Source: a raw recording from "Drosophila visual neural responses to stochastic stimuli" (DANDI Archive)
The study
The authors altered ion channel expression in single cell types of the fly motion-detection circuit to ask how the timing of inputs to the direction-selective T4 and T5 cells sets speed tuning. Tm3 neurons are excitatory medulla inputs to T4, which responds to light edges.

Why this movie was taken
It is one of many recordings of Tm3 voltage in control flies and flies with channel RNAi in Tm3. This is a living female control (Tm3_ArcLD, no manipulation listed). The single grey panel shows ArcLight, a voltage indicator that dims slightly on depolarisation, excited at 930 nm. Visual stimuli were used in the session, but what was shown during this clip is not stored. The clip runs 0 to 59.69 s (195 frames, about 0.31 s apart, each averaging 4 raw frames), timed from the stated 13 Hz rate; the series header says 3 Hz, taken to be an error. It is an excerpt (raw frames 316-1095 of 10060), lightly smoothed, with fixed contrast. Averaging hides fast changes, and voltage signals may be too small to see. Stored frames appear already motion-corrected, which can leave black margins and jumps; one strongly shifted raw frame was moved back. Bleaching is uncorrected. Stripes or uniform flicker are probably stray stimulus light. Scale and orientation are unknown.

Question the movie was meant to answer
How does the membrane voltage of unmanipulated Tm3 neurons change over time during a visual stimulus session?

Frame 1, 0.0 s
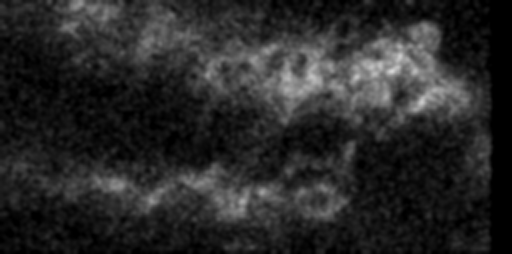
Tm3 neurons carry light-increment signals through the fly's medulla, and this frame catches a population of them labelled with the voltage indicator ArcLight in a living, unmanipulated animal. From other work, the lamina neuron L1 hyperpolarises when light rises and releases less glutamate. This relieves inhibition of Tm3, which depolarises quickly and transiently and releases acetylcholine onto T4 dendrites in medulla layer M10. T4 compares this input with others of different timing to compute motion direction, so Tm3's membrane kinetics should help set speed tuning. These control cells give the baseline against which channel knockdown in Tm3 is judged.

Tm3 membrane lies in two roughly parallel bands with a dim zone between them, as expected for a columnar neuron that branches in separate layers and is joined by thin neurites. The bands are probably arbors in different medulla layers, but with orientation unknown I can't say which is distal. Within the broader band, ArcLight outlines lobes and loops around dark gaps, consistent with packed neurites in membrane, with unlabelled processes filling the gaps.

Brightness here reflects how much indicator-bearing membrane is in the plane as well as voltage, so one frame cannot say whether Tm3 is at rest or depolarised; only dimming or brightening over time could.

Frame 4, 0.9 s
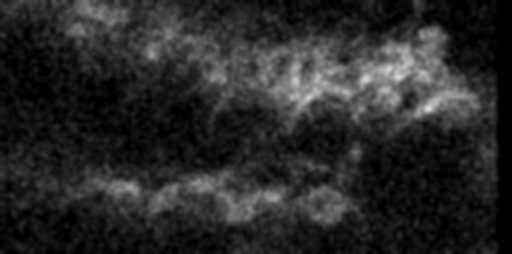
Tm3 may already be showing a shared voltage swing in this first second. ArcLight in both layers is about 2% below its local average at 0.6 s and about 4% above it at 0.9 s, as expected if many Tm3 cells were more depolarised and then repolarised together. Tissue without labelled membrane is not dimmer at 0.6 s, so stray light does not explain the change. A single swing is still weak evidence, because other membrane is coming into view at the same time.

Both layers also move sideways together, but the image margin moves with them by nearly the same amount, so most of that shift is motion correction rather than brain movement. By 0.9 s thin, curved neurites stand out along the inner edge of the broader band, reaching into the dim zone, and the rounded structure at the end of the narrower band looks more filled than ringed. Neurites cannot grow this fast, so these are sharper or slightly deeper views of the same cells. They support the earlier idea of thin links between layers, though none can be followed all the way across.

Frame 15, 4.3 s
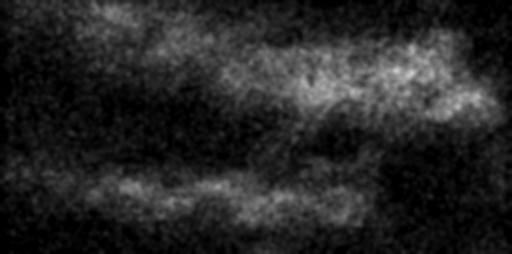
Tm3 membrane voltage is probably oscillating in step across the population. From 0.9 to 4.3 s ArcLight in both layers dims and brightens together by about 4% either side of its average, roughly once every 0.8 s, with clear dim points near 1.2, 2.8 and 3.7 s and bright ones near 0.9, 2.5 and 3.4 s. Each dimming would be a shared depolarisation. Stray light in unlabelled tissue flickers at the same rhythm but out of step with the arbors, so the cells are probably following a flickering stimulus. Added light alone would not give a change that grows with the amount of labelled membrane. The true rate may be faster, since each frame averages 0.3 s.

Up to 3.7 s the same arbors stay recognisable, and the rounded structure ending the narrower layer looks ringed again from 1.5 s. At 4.3 s the slanting neurite, the dark gap beside it and the ring all blur. The image margins are smeared as well, so this frame probably averages views that motion correction placed differently; a true brain jolt can't be separated from that. A faint oblique strand crosses part of the dim zone, probably an interlayer neurite.

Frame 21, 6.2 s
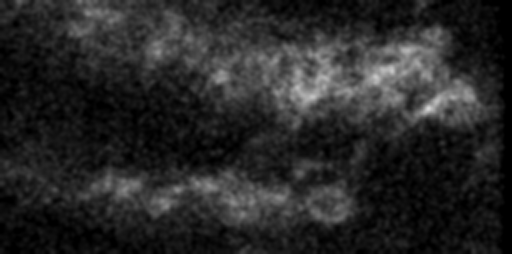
Tm3's shared rhythm continues: both layers are dim at 4.6 s, brighter by about 4% above average at 4.9 s, dim again at 5.2 s, bright around 5.5 s and dim at 6.2 s. The layers rise and fall together, and so does the rounded lobe beside the broader layer, as expected if the labelled cells depolarise and repolarise in step. Part of the rise from 4.6 to 4.9 s comes with sharpening, but the later swings occur with the outlines intact.

The arbors regain their earlier outlines within about 0.6 s. Both layers are still blurred at 4.6 s, but by 4.9 s the slanting neurite, the dark gap beside it and the ring have all reappeared, and the image margin has returned with them. The same membrane is therefore still in the plane, and the blur was brief, more likely uneven motion correction than lasting displacement of the brain.

Around 5.5 s the slanting neurite tapers into the dim zone toward faint processes above the ringed structure, a possible interlayer link, but its continuity is uncertain.

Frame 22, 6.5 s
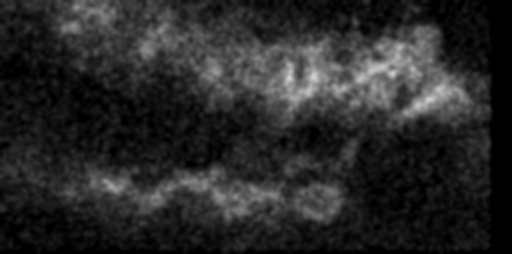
Tm3 membrane probably repolarises in this step. From 6.2 to 6.5 s ArcLight brightens by about 6% in both layers and by more in the rounded lobe beside the slanting neurite, while unlabelled tissue hardly changes. A simultaneous rise in separate layers is the bright phase of the rhythm seen since the start, the opposite of the dimming that depolarisation gives.

Both layers jump sideways together, along with the slanting neurite and the ringed structure. The image margin jumps by the same amount, so this shift is motion correction, not brain movement. Two bright strands now flank a narrow dark gap in the broader layer, and the gap beside the slanting neurite is clearer, while a nearby bright spot has become diffuse. These small local changes may reflect less smearing within the frame and come on top of the general brightening.

The short oblique process in the dim zone persists, so it is probably a real neurite. The slanting neurite's faint tail ends more abruptly, however, leaving the suggested interlayer link unconfirmed.

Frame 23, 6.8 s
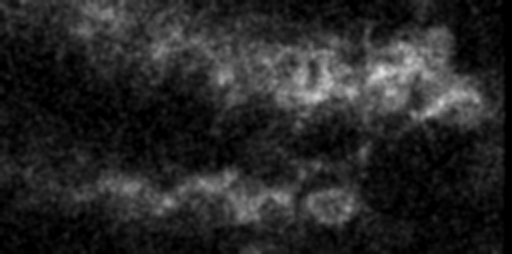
Tm3 probably depolarises again in this step: ArcLight dims by about 4 to 6% in both layers together, reversing the brightening at 6.5 s. Stray light also falls here, but that accounts for only a small part of the change. This keeps to the rhythm of the preceding seconds, with separate layers moving as one.

Both layers shift back together with the image margin, so the displacement is again motion correction. Within the broader layer, the strand that looked continuous at 6.5 s is now broken by a dim cleft separating two membrane-rich lobes. They may be arbors of neighbouring columns, though single cells can't be resolved. A faint, thin process rises from the layer's outer edge in line with this cleft, and weak signal continues below it toward the short oblique process in the dim zone. This alignment suggests a neurite running across the layers, as expected for Tm3. It remains tentative, because the signal is broken and close to noise.

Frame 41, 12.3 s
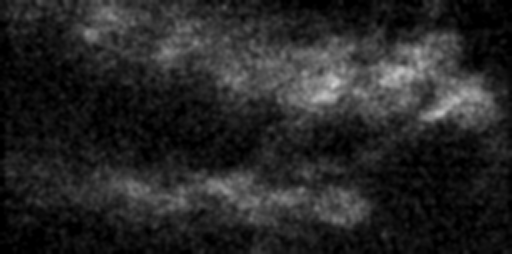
Tm3 keeps its shared voltage rhythm throughout these five seconds. Both layers dim and brighten together by roughly 4 to 5%, with strong dim points at 7.7, 10.8, 11.7 and 12.3 s and bright ones at 7.4, 8.9, 10.5 and 11.4 s, and the two layers stay in step. There is little slow change beneath the rhythm. Stimulus light leaking into unlabelled tissue still flickers at the same rate, so Tm3 is probably following light that brightens and darkens repeatedly, depolarising once per cycle.

More of the thin neurites can be made out. At 7.7 s, and more faintly at 9.5 and 10.5 s, the slanting neurite's tail runs in line with the short oblique process above the ringed structure. That makes it at least as good an interlayer candidate as the cleft route. Around 10.5 s another strand slants from the broader layer into the dim zone. These are probably links between Tm3 arbors, though none is continuous.

By 12.3 s the ring has blurred and the fine processes have faded. The margins are smeared again, as at 4.3 s, so uneven motion correction probably causes the blur, on top of a dim phase of the rhythm.

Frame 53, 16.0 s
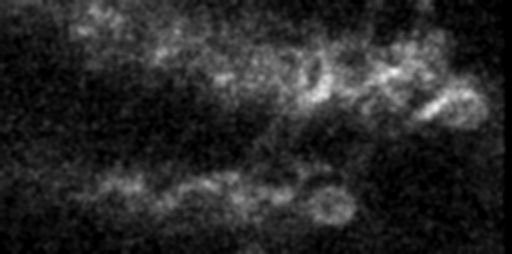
Tm3's shared voltage rhythm stops. After the dim point at 12.3 s, ArcLight in the broader layer varies by only about 1%, a third of its earlier swing, and the narrower layer also becomes steadier. The regular flicker of stray light ends at the same time, so the stimulus that drove the cells has probably ended or changed. The joint stop is good evidence that the earlier rhythm was light-driven, and shows that Tm3 does not keep oscillating by itself.

The arbors blur at 13.5 and 14.2 s and recover from 14.8 to 16.0 s. The whole view is displaced until about 14.5 s and the margins move with it, so motion correction accounts for much of this; the fly may also have moved.

At 12.9 s, and again at 14.8 s, the slanting neurite's tail extends into the dim zone toward the narrower layer, though the final stretch is too faint to follow. In the steadier tissue, ArcLight outlines a closed loop around a dark gap in the broader layer, and the ring ending the narrower layer returns. Tm3 membrane may wrap unlabelled processes there. Thin processes leaving the broader layer's outer edge at 12.9 and 15.4 s may be fibres to cell bodies or axons, depending on orientation.

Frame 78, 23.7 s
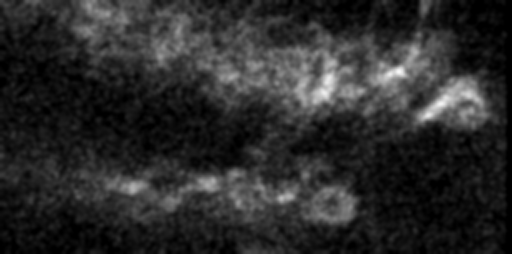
Tm3 shows no shared voltage response over these eight seconds; neither the earlier rhythm nor a sustained shared dimming is present. Most membrane slowly brightens instead, by about 4% in the narrower layer and 5 to 9% over much of the broader one, while the part of the broader layer nearest its rounded end lobe fades by about 5%. Unequal drifts like these suggest slow movement in depth rather than voltage.

The rounded lobe is probably a cell body: by 23.1 to 23.7 s ArcLight forms a rim around a dim centre, as expected for membrane surrounding a nucleus, and it narrows to a single tapering process. The slanting neurite is then its primary neurite. Its faint far stretch, absent at 16 s, appears on a steady path toward the narrower layer from about 18 s and is still there at 23.7 s. That path is odd for Tm3, because Tm cell bodies lie in the medulla cortex and send their axons through the medulla (PMC6797552).

A thin fibre outside the broader layer, only a spot at 16.0 s, reaches the layer's edge by 21.2 s and by 23.7 s runs into the bright strand inside. It probably carries signals to or from that arbor, as a cell-body fibre or an axon.

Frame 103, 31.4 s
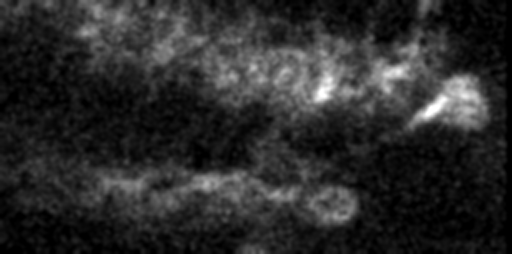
Tm3 shows no shared rhythm or sustained shared dimming over these eight seconds, and the plane probably keeps drifting slowly in depth. The probable cell body brightens by about 12% and most of both layers by about 4%, while the part of the broader layer next to the body fades a little. The narrower layer's brightest beads soften soon after 23.7 s and then look more like a continuous strand. A common depolarisation should dim both layers together, so a focus change is likelier, although local voltage differences can't be excluded.

The drift brings more of the cell body's neurite into view. Its far stretch strengthens gradually along one path and at 30.2 s reaches toward the processes above the ringed structure; it is still present at 31.4 s, though close to noise in any single frame. The final contact is unresolved. Also at 30.2 s, the outer fibre lines up with the bright strand and a thin extension deeper into the broader layer, supporting the view that it serves that arbor.

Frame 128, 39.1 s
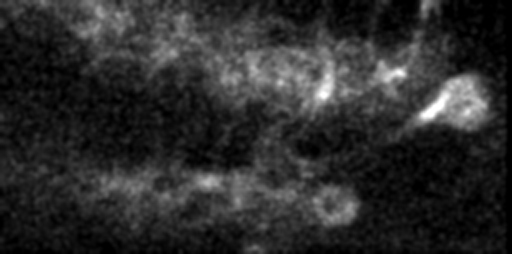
Tm3 again shows no shared voltage change, and slow movement in depth instead makes its repeating columnar layout clearer. The narrower layer keeps its overall brightness while its outlines soften somewhat by 39.1 s. The probable cell body brightens by about 9%, but the part of the broader layer beside it fades by about 5%, which fits a changing plane better than a common depolarisation. The ring ending the narrower layer blurs around 36.6 s and is distinct again by 39.1 s.

The cell body's neurite now stays visible well into the dim zone, heading for the arched processes above the narrower layer. At 33.8 and 36.6 s another process runs from beneath the broader layer's bright strand toward the same arches. Averaged over the interval, several thinner fibres also rise from the narrower layer toward the broader one at intervals along it. These are probably neurites joining Tm3 arbors in separate columns, as expected if each column's cell links the two layers. The outer fibre again meets its arbor from 32.6 to 36.6 s, and fainter fibres enter beside it at 35.1 and 39.1 s.

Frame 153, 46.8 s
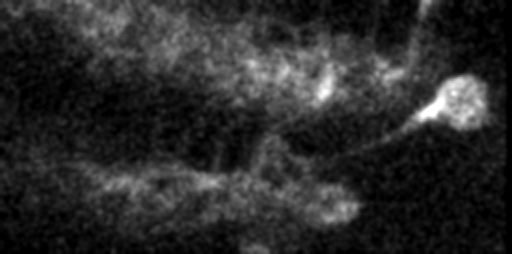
Tm3 shows no sustained, shared voltage change, though both layers dim together briefly at 44.3 s. ArcLight falls by about 8% in the middle of the broader layer and 5% in the narrower one for a single frame, with smaller shared dips nearby and recovery by 46.5 s. The arbors keep their pattern and the probable cell body does not dim at 44.3 s. This could be a short depolarisation of the arbors, but one unrepeated dip during drift in depth can't be distinguished from a small movement.

The slower changes differ by place. The membrane where the outer fibre enters fades by about 16% over the interval, the neighbouring bright strand holds, and the cell body becomes brighter and rounder. The ring ending the narrower layer fills at 43.1 s and reopens at 44.3 s. These mixed changes favour focus.

The cell body's neurite reaches further from 40.3 s. By 46.8 s it runs almost unbroken to the arched processes just above the narrower layer, beside the ringed structure rather than clearly into it, probably entering the neuropil there. Thin upright processes above the narrower layer at 46.8 s may be interlayer links in other columns.

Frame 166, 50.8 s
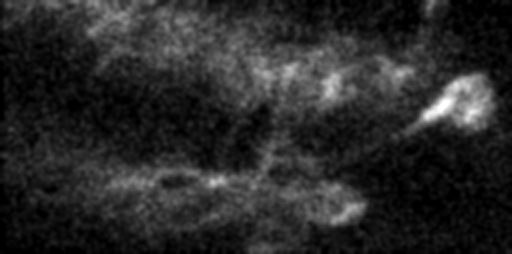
Tm3 shows no shared response of the earlier rhythmic kind, and the plane continues to drift in depth. Brightness falls unevenly: by 12 to 15% in the middle and near end of the broader layer, about 9% in the probable cell body, 5% in the narrower layer and hardly at all in the ringed structure. A common depolarisation would be expected to act more evenly, so changing focus is likelier.

The cell body shows a dimmer centre at 48.6 s and a single tapering neurite. That neurite reaches the arched processes throughout; it is fainter at 50.8 s but still follows the same path. A swollen arbor can't be excluded, but a cell body with its primary neurite entering the neuropil fits better.

The arch, a loop around a dark gap at 48.0 and 48.6 s, gives way by 50.8 s to an upright strand that climbs from the narrower layer almost to the underside of the broader one. This strand, like the thinner fibres crossing the dim zone beside it, is a good candidate for a Tm3 interlayer link.

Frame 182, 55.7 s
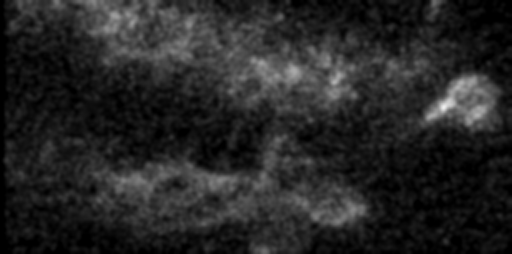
Tm3 shows no separable voltage response, while a slow fall in brightness across much of the view points to further drift in depth. The probable cell body and the end of the broader layer beside it both dim by about a quarter, the ringed structure by a fifth and the middle of the broader layer by about an eighth. The narrower layer falls by only 4% and the broader layer's far end holds. So graded a loss across the tissue is hard to explain by one shared depolarisation, and the cell body is not dimming alone.

The cell-body reading strengthens: by 54.2 s ArcLight forms a clear rim around a dim, rounded centre, as expected when membrane-bound indicator surrounds a nucleus. Its neurite still reaches the arched processes at 51.7 s and then fades gradually, becoming hard to follow by 55.7 s as the plane moves off it.

The route remains puzzling, because Tm cell bodies lie in the medulla cortex. This may be an oblique view at the neuropil's edge, or another cell type labelled by the driver; T2 and T3 cells, for example, have bodies between medulla and lobula and fibres along the proximal medulla (PMC6797552). The separate upright strand nearly spans the layers at 53.2 s, so it remains the better Tm3 interlayer candidate.

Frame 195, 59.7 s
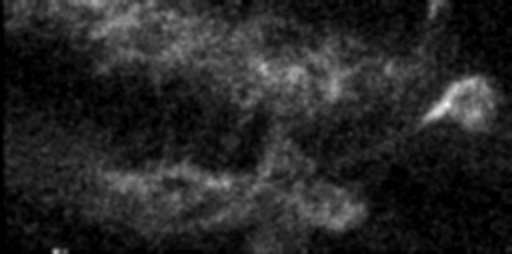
Tm3 ends the clip with no shared rhythm or sustained shared dimming, and the tissue is close to steady: most of the broader layer and the ringed structure change by about 2% or less, and the narrower layer brightens by about 4%. The probable cell body loses another 7%, far less than in the preceding seconds, while its rim stays distinct. Slowing drift in depth explains this better than depolarisation of that cell. Its neurite extends furthest at 56.3 s and is fainter afterwards.

The strongest interlayer candidate becomes more convincing. At 56.3 s the upright strand spans the dim zone from the narrower layer to the underside of the broader one, and after fading at 56.9 s it returns along the same path through 59.1 s. Its lower end divides into two limbs at 56.3 and 57.8 s, probably a neurite branching into its arbor, though two overlapping fibres would look similar.

Over the minute, Tm3's one clear voltage signal was the rhythm shared by both layers until about 12.5 s, which stopped with the stimulus flicker. The slow changes since then mostly track depth. Smaller responses may be present, but finding them would need averaging over many stimulus-aligned repeats within single arbors.

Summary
Tm3 carries light-increment signals through the medulla. From other work, when L1 falls silent in brighter light, Tm3 depolarises and excites T4 in layer M10, so its membrane kinetics should help set T4's speed tuning. In these unmanipulated cells, ArcLight outlines two layers of membrane, probably arbors at different medulla depths, separated by a zone crossed by thin neurites.

From the start until about 12.5 s, both layers dim and brighten together by about 4% either side of average, roughly every 0.8 s as sampled. This is probably a shared voltage response to flickering light, and it stops when the stimulus flicker leaking into the image stops. The brief blurs near 4.3 s and from 12.3 to 14.2 s come with shifts of the image margin, so they are mostly uneven motion correction. From about 16 s slow drift in depth brings different membrane into view: a rounded body beside the broader layer brightens until about 48 s and then fades, with a rim around a dim centre by about 23 s, and its neurite appears gradually. From 50.8 s an upright strand is the best single candidate for a Tm3 interlayer link.

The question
The movie answers the question in part. Tm3 voltage probably follows the first stimulus in step across both layers. The signal scales with labelled membrane, whereas stray light flickers at the same rate about a third of a cycle out of step. Later bursts of stray light of similar strength bring no comparable change in the arbors, which argues against a detector artefact. The rate appears as 1.25 per second, but each frame averages 0.3 s; the timing of stray light down the image fits a faster flicker near 2 per second at least as well. If so, the true swings are larger and depolarisation would lag the light by a little under 0.1 s, but this is a guess. After 12.6 s no shared rhythm above about 1% is found. A one-frame shared dip at 44.3 s is uncertain. Slow voltage trends can't be separated from depth drift or bleaching, and without a stimulus record the response can't be tied to light increments.

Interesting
1. The rhythm is nearly simultaneous in both layers and appears in the rounded body too (0 to 12.5 s). Tm3 may follow full-field flicker as a population; glow from neighbouring arbors could contribute to the body's share. Confidence is fairly high that it is voltage, and low about its true rate. Unaveraged frames aligned to the stimulus would settle this, and comparison with the channel-RNAi flies could show whether the lag changes.

2. The probable cell body sends its neurite toward the narrower layer (46.8, 56.3 s). Tm cell bodies lie in the medulla cortex, while T2 and T3 bodies lie between medulla and lobula with fibres along the proximal medulla (PMC6797552). It could be an oblique view at the neuropil's edge or another labelled cell type. I am fairly confident it is a soma, but unsure of its identity. Sparse labelling with a nuclear marker and a z-stack would test this. The ring of nearly the same size ending the narrower layer (0.0, 16.0 s) could be a second soma.

3. Several thin fibres cross the dim zone, and the upright strand divides near the narrower layer (56.3, 57.8 s). They could be Tm3 neurites joining arbors in separate columns; overlapping fibres are possible. Confidence is moderate. Single-cell labelling or matching to the connectome would decide.

